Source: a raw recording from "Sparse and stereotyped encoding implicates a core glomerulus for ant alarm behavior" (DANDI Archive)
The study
The authors image odour-evoked calcium signals in the antennal lobe, the first smell centre of the brain, of living clonal raider ants (Ooceraea biroi). They ask how alarm pheromones are represented across its glomeruli and how alike this is between individuals. Ants received alarm pheromones, general odorants or paraffin oil (negative control).

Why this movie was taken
It is one trial of the general odorant set. A 60-day-old worker (line B; ObirOrco-QF2, 15xQUAS-GCaMP6s, ie1-DsRed) received 48% isopropanol for 5 s, from 2.3 to 7.3 s. GCaMP6s is in olfactory sensory neuron axons and brightens as calcium rises. Two-photon imaging of the right antennal lobe; up is lateral, right is anterior. Left panel: fluorescence. Right panel: rise over the first two volumes, black 0% or less to white +150%; falls are not shown, and movement or depth drift can cause speckle or bright edges. Maximum projection of 8 of 33 planes, 15 µm apart, 35-140 µm deep, so depth is lost and parts between planes are missed. Sideways shifts were corrected; bleaching was not. 40 frames, about 1.2 s apart, 0 to 47.18 s; 0.385 µm per pixel; no printed clock or scale bar.

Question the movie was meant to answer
Does fluorescence in the antennal lobe change around the isopropanol stimulus, and if so where, when and for how long?

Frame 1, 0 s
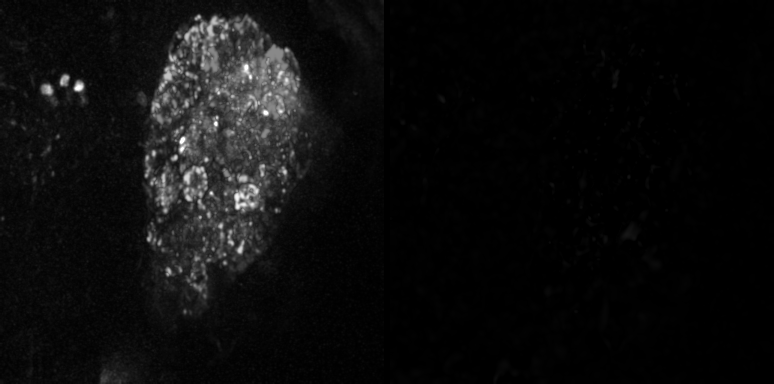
This is the first smell centre of an ant's brain, an antennal lobe packed with glomeruli. Olfactory sensory neurons in the antenna send their axons here, and from work in insects, neurons using the same odorant receptor generally converge on the same glomerulus. Odour binding opens receptor-Orco channels, the neurons spike, and calcium enters their terminals, driving transmitter release onto projection neurons and local interneurons. Those partners are unlabelled here, so GCaMP6s reports only sensory input. The trial asks which glomeruli isopropanol recruits, and for how long, after it is switched on at 2.3 s; the vapour must still travel to the antenna, so input may begin later than that.

The lobe is now at rest, before odour. Resting GCaMP6s fluorescence fills it with punctate axon terminals, and some glomeruli in its medial half appear as rings, suggesting that terminals cluster at their rims. Brightness varies between glomeruli, but it mixes reporter level, axon density and resting calcium, so bright ones are not necessarily active. The few bright bodies posterior to the lobe may be labelled cells outside it; their identity is unclear. The change map is almost empty, with one faint patch toward the medial-anterior side. Because this volume helps define the baseline, that emptiness is partly built in, and the patch sets a noise level rather than showing a response.

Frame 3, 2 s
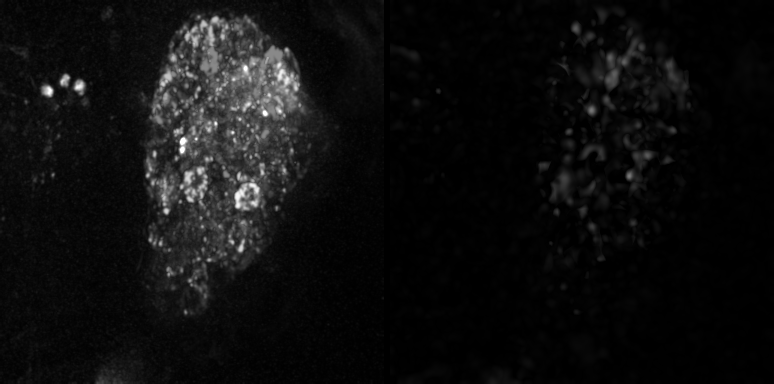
The brain has probably shifted slightly in depth just as isopropanol arrives, so a sensory response cannot yet be separated from movement. This volume begins about 0.1 s after odour onset and is the first outside the baseline. The change map goes from nearly empty at 1.2 s to weak patches scattered over most of the lobe, strongest in its lateral half.

Calcium entering receptor axon terminals could do this, but I would expect whole glomeruli to brighten. Instead many patches are specks, crescents and wedges, and the resting anatomy has changed too: of the two ring-like glomeruli, the posterior one looks more broken and the anterior one more complete, as if the planes now cut them at other levels. Faint structures posterior to the lobe also changed. The ant may have moved, by chance or in reaction to the stimulus. Some broader lateral patches could be early odour input; if so, they should grow and hold a glomerular shape while odour continues.

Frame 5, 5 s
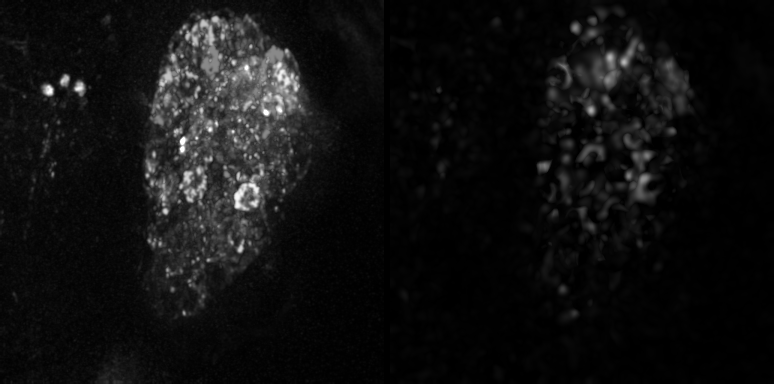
The brain is moving more clearly than it is responding, although isopropanol is on. At 3.6 s the scattered specks and crescents faded, while two broader patches stayed in the lateral lobe, one near its middle and one at the anterior edge. Input that persists with the odour would fit receptor axons firing continuously, keeping calcium high in their terminals. At 4.8 s the middle patch nearly doubles, from about 24 to 45% above baseline, but the terminals there also look less like their resting pattern than at 3.6 s, so displacement explains the jump better than firing. The anterior-edge patch stays at about 25%.

The crescents then returned over the rest of the lobe, including a strong one beside the anterior ring glomerulus, whose ring now looks wider and more open. That favours a repeated depth shift over widespread recruitment, so the movement suspected at 2 s was not one lasting step; muscle activity or haemolymph pumping might cause it. The lateral patches already showed about 0.1 s after nominal onset, and published analysis of this preparation counts the first five volumes as coming before responses are typically seen (PMC11265976), so motion probably accounts for much of them. Just medial to the anterior edge, terminals around one glomerulus's rim have begun to brighten, which could be the first sensory input.

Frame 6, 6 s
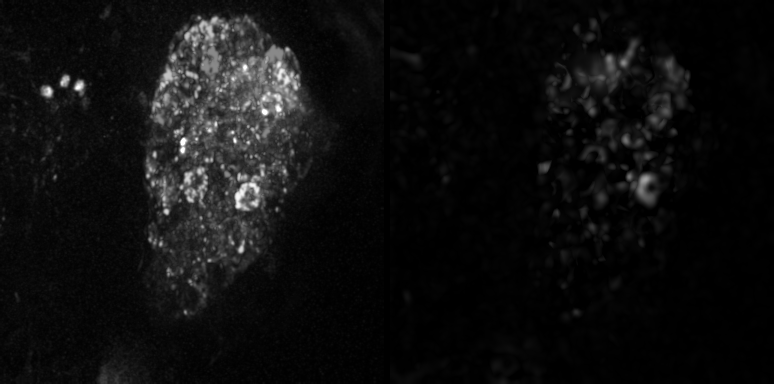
A better candidate for odour input is emerging while the first two fade, with isopropanol still on. The group just medial to the anterior edge has brightened in every volume since 3.6 s, from about 6 to 24% above baseline, and much of it lies over one glomerulus whose rim terminals brighten in the raw fluorescence too. A steady rise confined to a glomerulus fits calcium entering the terminals of one receptor type, although the planes have not yet returned to their starting depth. The middle lateral patch has dimmed and broken up, so its strengthening at 4.8 s was probably mostly movement. Receptor adaptation or presynaptic inhibition from local interneurons could also lower terminal calcium, but neither can be seen here. The anterior-edge patch has slipped slightly, to about 21%.

Beside the anterior ring glomerulus, the crescent has closed into a nearly complete ring. That shape could be calcium rising in terminals at the rim of a neighbouring glomerulus, which would be more convincing than a one-sided edge. But it borders a very bright structure, and faint structures posterior to the lobe have changed again, so a depth shift bringing terminals into the planes remains at least as likely. Most other crescents have weakened, arguing against widespread recruitment.

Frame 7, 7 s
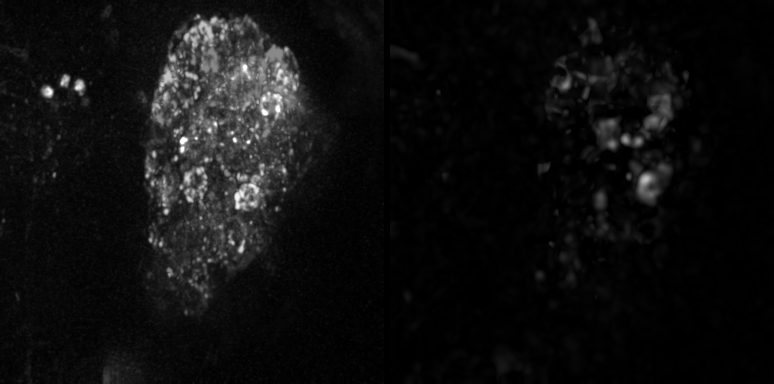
Receptor axons feeding a few glomeruli are now probably raising their calcium, the first convincing sign of odour input in this trial. The anterior group has climbed from about 24 to 34% above baseline, and terminals around one glomerulus, whose ring was only faint at rest, now light up as a clear ring about 9 µm across. Meanwhile the anterior ring glomerulus has regained much of its clumpy resting look, so the signal grows while the displacement recedes, the opposite of what displacement alone should do. The anterior-edge and middle lateral patches have faded with the shift, as displaced terminals would.

A compact patch and two round spots stand out near the lobe's centre; the spots have been building since 2 to 4 s and are now among the brightest terminals, so a few axons there may be active too. Receptor neurons can spike within milliseconds of odour arrival in flies (PMC6147046), so a start 4 to 5 s into the pulse implies that the vapour reached the antenna late. That fits this preparation, where published analysis integrates responses from the sixth volume onward (PMC11265976) and where another isopropanol trial of this ant shows the same region rising at 6 to 7 s. The ring farther medially remains ambiguous. This volume begins almost as isopropanol ends, so decay cannot yet be judged.

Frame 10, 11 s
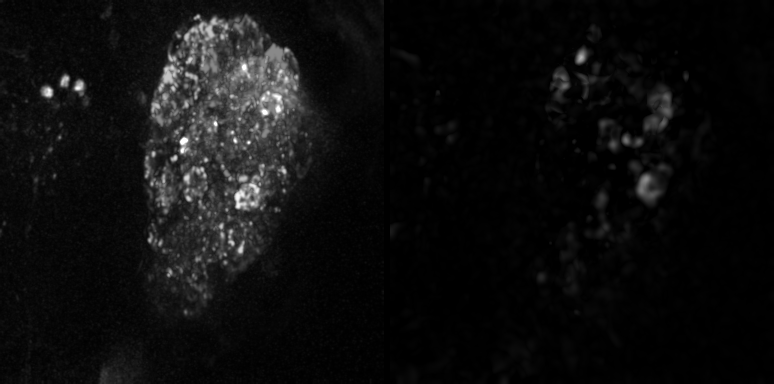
The likely odour response holds for about 3.6 s after isopropanol stops. The anterior group is steady at about 34% until 8 s and has eased to 28% by 11 s, while the two round spots near the centre and the near-complete ring beside the anterior ring glomerulus also keep their places and shapes through four volumes. Only the broader central patch clearly fades by 11 s. Through this time the anatomy of both ring glomeruli stays close to its resting state, so a lasting depth offset is a poor explanation for the anterior group, and raised calcium in its receptor axon terminals a better one.

Calcium clearance and GCaMP6s unbinding should take a few seconds at most, so this persistence would need lingering vapour, late delivery or continued axon firing. It is not unusual: in projection neurons of another ant, odour responses often took several seconds to return to baseline (PMC2841603). In the posterolateral lobe, crescents still rearrange and a compact spot brightens from 8 s to about 50% at 11 s, so some local movement probably continues, although late local activity is possible.

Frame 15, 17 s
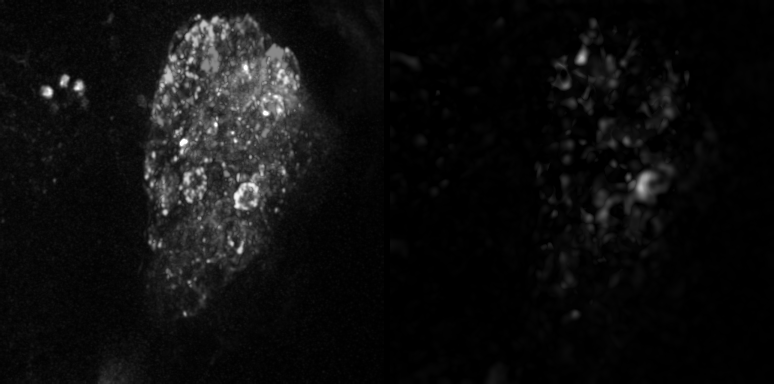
The likely odour input is declining, about 4 to 10 s after isopropanol stopped, while the brain starts to shift again. The anterior group falls gradually from 28% above baseline at 12 s to 16% at 17 s, about half its peak, and its rim terminals dim with it. The two central spots also weaken, most clearly from 15 s. A smooth fall over several volumes fits calcium draining from receptor axon terminals as the vapour clears; it is slower than GCaMP6s alone should be, so some firing probably continued. In this ant's other isopropanol trial the same region also falls over these seconds.

The ring beside the anterior ring glomerulus behaves differently: it fluctuates between about 35 and 52% with no trend, so it neither follows the anterior group down nor clearly strengthens. By 17 s the neighbouring glomerulus has changed from a clumpy disc to a cleaner, hollow ring, and terminals in the medial-posterior lobe have thinned out, as expected if the planes now cut the tissue at another depth. New specks scattered through the lobe at 17 s point the same way, so that volume mixes falling calcium with displacement.

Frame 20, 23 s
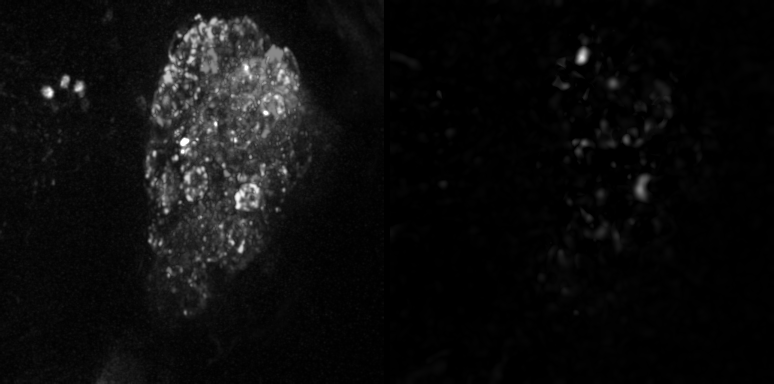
The lobe is settling back toward its baseline appearance, with the anterior group now at about 7% and no lasting new sensory input in the 10 to 16 s after isopropanol ended. The settling is uneven. A broad band and a round spot near the lobe's centre, seen briefly at 15 s, return at 18 s; the band fades within a volume or two and the spot by 22 s. Patches across much of the lobe then strengthen together at 22 s and drop at 23 s. Separate glomeruli could share a burst of receptor firing, but GCaMP6s in terminals should not usually fall so fast, and the anterior ring glomerulus loses its resting look at 22 s and regains it at 23 s, so brief brain movement is more likely.

The ring beside the anterior ring glomerulus has opened into a crescent along that glomerulus's anterior edge. Its flare at 22 s coincides with the movement, so bright terminals being displaced explain much of what remains; that does not exclude raised calcium earlier, when the ring was closed and the neighbouring anatomy undisturbed. The compact posterolateral spot from 10 to 11 s holds nearly steady, either from terminals still shifted into the planes or from continuing local activity unrelated to the pulse. A bead beside the lobe's brightest terminals also appears at 22 s.

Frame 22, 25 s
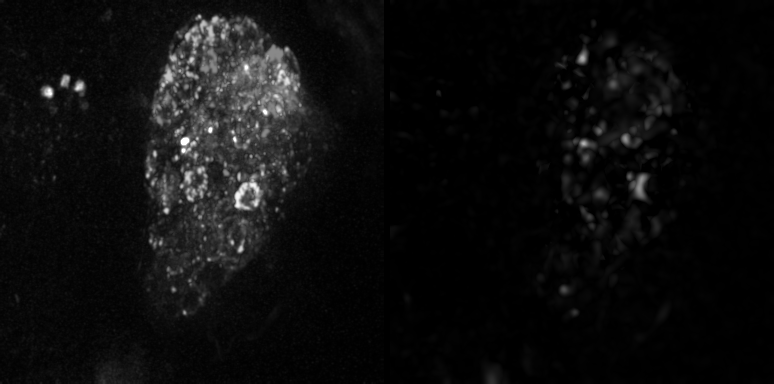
The brain is moving again rather than responding to isopropanol, which ended about 17 s ago, so my reading at 23 s that the lobe was settling was premature. At 24 s the crescent on the anterior ring glomerulus strengthens, and a bright arc appears just posterior and medial to it. The arc is gone one volume later, faster than GCaMP6s in terminals should usually decay, and such a brief curved edge fits bright terminals being displaced.

By 25 s the ring glomerulus has become a cleaner, hollow ring again, and a faint structure well outside the lobe on its medial side rises too. Both suggest that the planes now cut the tissue at another depth. Weak, diffuse patches across the anterolateral lobe last both volumes; low spontaneous receptor firing could contribute, but their timing does not tie them to the pulse. The compact posterolateral spot shrinks to a dimmer wedge, making steady local activity a less convincing explanation for it.

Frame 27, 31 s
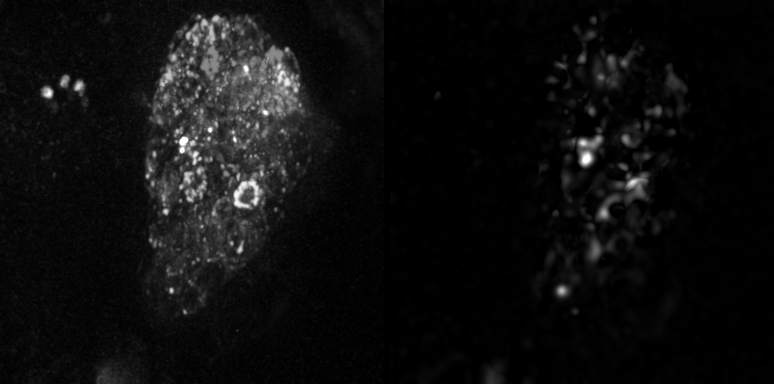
The lobe is still changing mainly through movement, 18 to 24 s after isopropanol stopped, with no new sensory input that can be tied to the pulse. The arc posterior and medial to the anterior ring glomerulus, lost at 25 s, is back at 27 s and then waxes and wanes until 31 s. Such repeated switching at a glomerular rim fits bright terminals moving in and out of the planes. At 31 s the crescent on the ring glomerulus shifts to its lateral edge, the ring itself looks wider, and patches across the lobe strengthen together, which also suggests displacement.

One spot behaves differently. In the posterior middle of the lobe, bead-like terminals beside the brightest ones, one of them already raised from 22 s, strengthen as a group from 28 s, persist at 30 s while most patches dim, and are strongest at 31 s, when the change map reaches its ceiling. Spontaneous firing of a few receptor axons could raise calcium there, but slow depth drift is as likely, and the onset is too late for a direct odour response.

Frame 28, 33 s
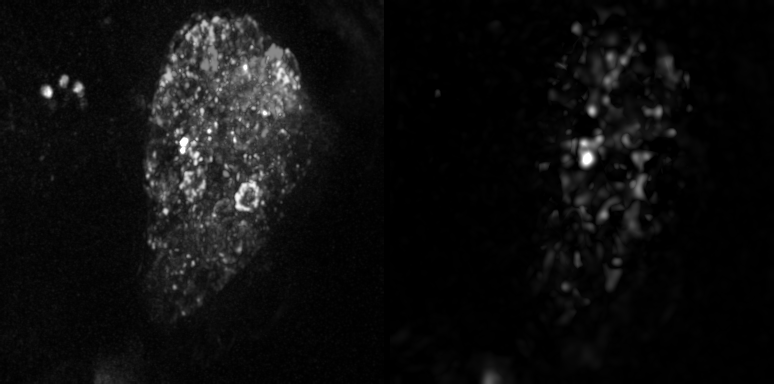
The medial part of the lobe has abruptly moved relative to the imaging planes, about 25 s after isopropanol ended, so this is not odour input. Between consecutive volumes, the smooth glomerular outlines medial to the anterior ring glomerulus give way to an even scatter of terminals, and the lobe's anteromedial edge looks straighter. Calcium changes brightness but should not rearrange resting anatomy like this. The lateral lobe keeps most of its pattern; a brief jerk while only some depths were being scanned might explain that.

Most signals change accordingly. The bright spot near the medial tip drops sharply, the crescent on the ring glomerulus shrinks to a streak along its anterior side, the arc posterior and medial to it weakens, and new wedges appear medially.

The bead-like terminals in the posterior middle stay strong, even slightly broader, while their surroundings rearrange. That makes local spontaneous firing somewhat more plausible, though they could lie at a depth the jerk spared and still reflect slow drift.

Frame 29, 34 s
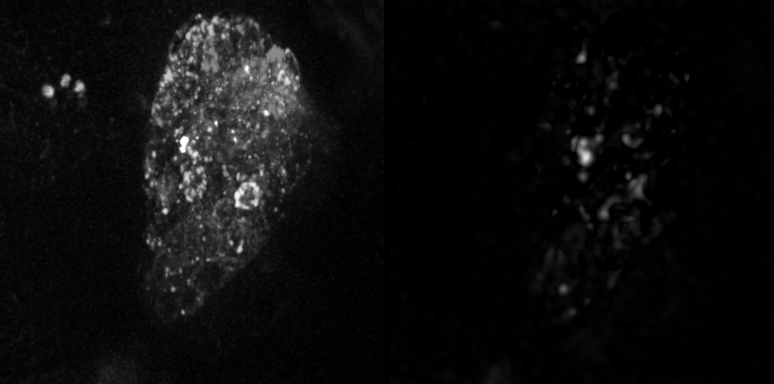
The medial lobe has largely moved back relative to the imaging planes, so the jerk at 33 s was mostly a brief excursion. Medial to the anterior ring glomerulus, smooth glomerular outlines with dark interiors replace the even scatter of terminals. Patches over much of the lobe, including the lateral half, fade together within one volume, as does the faint structure outside the lobe on its medial side. Calcium falling in step across so many receptor axon types, 27 s after isopropanol ended, is much less likely than bright terminals leaving the planes. My note at 33 s therefore probably understated how far the lateral lobe was displaced.

The bead-like terminals in the posterior middle remain the strongest signal, though their peak dims. Outlasting the return, their rise is not simply a product of the jerk; spontaneous firing with slowly falling calcium is possible, as is slow depth drift. The streak and arc bordering the ring glomerulus also persist, so some displacement probably remains.

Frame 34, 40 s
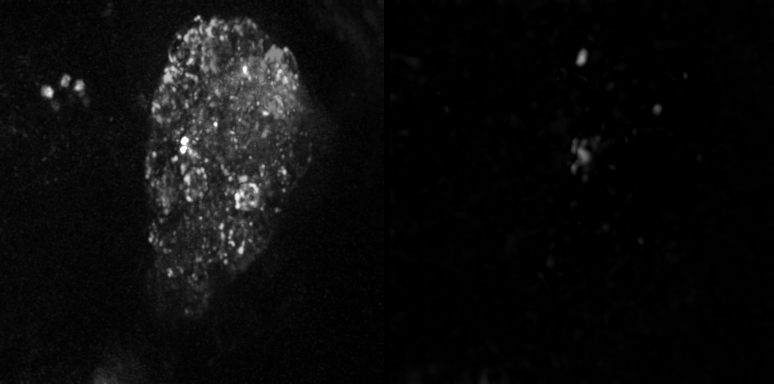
The brain has probably drifted back to roughly its starting depth, and most of the apparent activity has gone with it, about 33 s after isopropanol ended. At 36 s the arc posterior and medial to the anterior ring glomerulus flares again, but then patches fade across the lobe until the change map is nearly empty at 40 s. The anatomy changes too: the anterior ring glomerulus becomes clumpier and the posterior one a more complete ring, the reverse of the shift at 2 s, while scattered terminals reappear medially. This supports displacement as the source of the arcs, crescents and scattered patches. It does not explain away the anterior group: the anatomy was about as close to rest at 8 to 11 s, when that group was near 30%, as it is now, when the group is at about 4%. Resting fluorescence across the lobe has also fallen by about a sixth, probably by bleaching, so weak residual signals may be hidden, as would any calcium falling below baseline.

Three signals remain. The bead-like terminals in the posterior middle have dimmed but stay raised, and small spots persist near the lateral edge, where one is now clearer, and anterolaterally. With displacement reduced, spontaneous firing in a few receptor axons becomes more plausible, but small residual shifts remain possible and the timing does not tie any of them to isopropanol.

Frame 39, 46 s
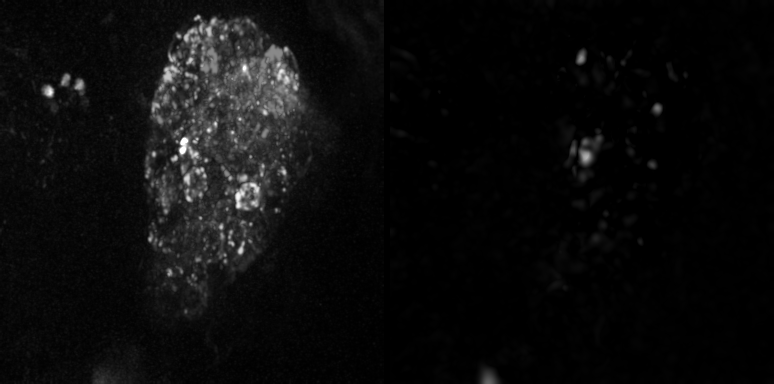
One small group of receptor axon terminals rises again on its own, about 34 to 39 s after isopropanol ended, while most of the lobe stays near baseline. The bead-like terminals in the posterior middle brighten at 41 s, dip at 42 s, peak around 44 to 45 s and are slightly dimmer at 46 s. Repeated bursts of spontaneous firing could drive calcium up and down like this, and the local rise makes that more plausible than before. However, narrow streaks border the central spot right beside the lobe's brightest terminals, where a tiny shift would also produce a large change.

The brain has not become still. Faint arcs and a spot near the medial tip come and go within a volume or two, and the structure outside the lobe medially is clearly brighter at 46 s. The small lateral spot holds steady, so it looks more like residual displacement or slow change than an odour response. The anterolateral spot, which lies over the anterior glomerulus that brightened early, grows from about 33 to 59% by 46 s; a few of its terminals may be firing again, but one spot cannot be told from a small shift. Nothing here reveals a delayed isopropanol response.

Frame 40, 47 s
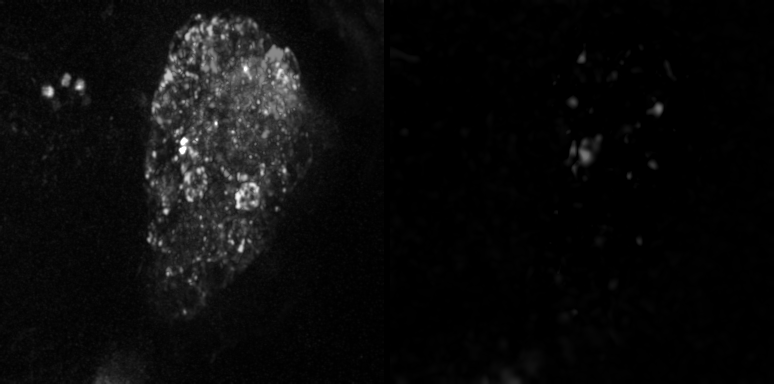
The bead-like terminals in the posterior middle dim together while keeping their arrangement, about 40 s after isopropanol ended. Calcium falling after a burst of firing in a few receptor axons would do this, but the streaks beside them persist, so a residual shift of the lobe's brightest terminals remains possible. The brain is still moving slightly: the structure outside the lobe medially drops sharply within one volume, and a glomerulus at the medial tip gains a clearer, dark-centred outline. The spot near the lateral edge shrinks, so its earlier steadiness did not last, while the anterolateral spot stays raised and a new posterolateral spot appears too late for direct odour input.

The recording ends with one good candidate for an isopropanol response, the anterior group that rose at 5 to 8 s and faded over the following 15 s. It built up while the resting anatomy was returning, whereas the early middle and anterior-edge lateral patches came and went with movement. Some central terminals may have taken part. Without an odour-free trial of this ant to compare, the response is probable rather than proven, and a weak response elsewhere, a drop in fluorescence or input between the imaged planes could have been missed.

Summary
Olfactory sensory neurons carry odour information from the antenna to glomeruli in the antennal lobe. When their receptor-Orco channels open, they fire and calcium enters their axon terminals, which GCaMP6s reports. At 0 s the terminals showed their resting pattern, some clustered at glomerular rims. Isopropanol was on from 2.3 to 7.3 s. Scattered patches appeared at about 2.4 s, but the resting anatomy changed with them, so the brain had probably shifted in depth; two lateral regions that lasted to 4.8 to 6 s probably belong to that shift. From about 5 s an anterior group rose, with one glomerulus lighting up as a ring. It peaked near 34% above baseline at 7 to 8 s, after the anatomy had largely returned, halved by 17 s and was near 7% at 23 s. Two central spots and a ring beside the anterior ring glomerulus rose with it; the spots later recovered in bursts, and the ring fluctuated without a trend until 17 s. Later changes were mostly displacement, including a jerk at 33 s that largely reversed by 34 s. By 40 s most signals had gone, but bead-like terminals in the posterior middle, raised from 22 to 25 s onward, peaked at 31 to 33 s and again at 44 to 45 s.

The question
Fluorescence does change around the stimulus, and part of the change is probably odour-driven. The best candidate is the anterior group, from about 5 to 6 s until 17 to 20 s. It grew while the displacement receded, and at 8 to 11 s the anatomy was as close to rest as at 40 s, when the group had gone. Another isopropanol trial of this ant shows the same region rising at 6 to 7 s, peaking near 10 s and fading by about 20 s. The lag behind the valve is shared by other odours in this preparation, so the vapour probably reaches the antenna late. The central spots and the medial ring are weaker candidates. The patches at 2.4 to 4.8 s in the lateral lobe cannot be assigned to odour, because they follow changes in anatomy. A response confined to few glomeruli would fit published work, in which the broad isopropanol response of young ants had largely disappeared by about 60 days (PMC11265976). No paraffin oil trial was available for comparison, and bleaching by about a sixth hides weak late signals.

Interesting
1. The anterior glomerulus may serve more than one odour. In this ant's ethylpyrazine trial a glomerulus at the same place also starts at about 7 to 8 s, but it rises several times higher and stays bright to the end, whereas isopropanol's signal fades within about 15 s. The shared receptor axons may be tuned to ethylpyrazine and only weakly driven by isopropanol. My confidence is moderate, because the depths were not matched. Dose series of both odours in one plane would test it.

2. Bead-like terminals in the posterior middle rise from 22 to 25 s, survive the 33 s jerk and fluctuate until the end. A few receptor axons may be firing spontaneously, as these neurons do in pupae (PMC13733831). My confidence is low to moderate, because they adjoin the lobe's brightest terminals. Fast volumes without odour, with a calcium-insensitive marker in the same axons, would test this.

3. The first clear displacement coincides with odour onset. The ant may react to the valve or air pulse with muscle contraction. My confidence is low: two of the five other recordings examined, from other ants, show an unusually large change at the same moment, but this ant's ethylpyrazine trial does not. Filming antennae and body during repeated isopropanol, paraffin oil and no-pulse trials would show whether movement is locked to the stimulus.

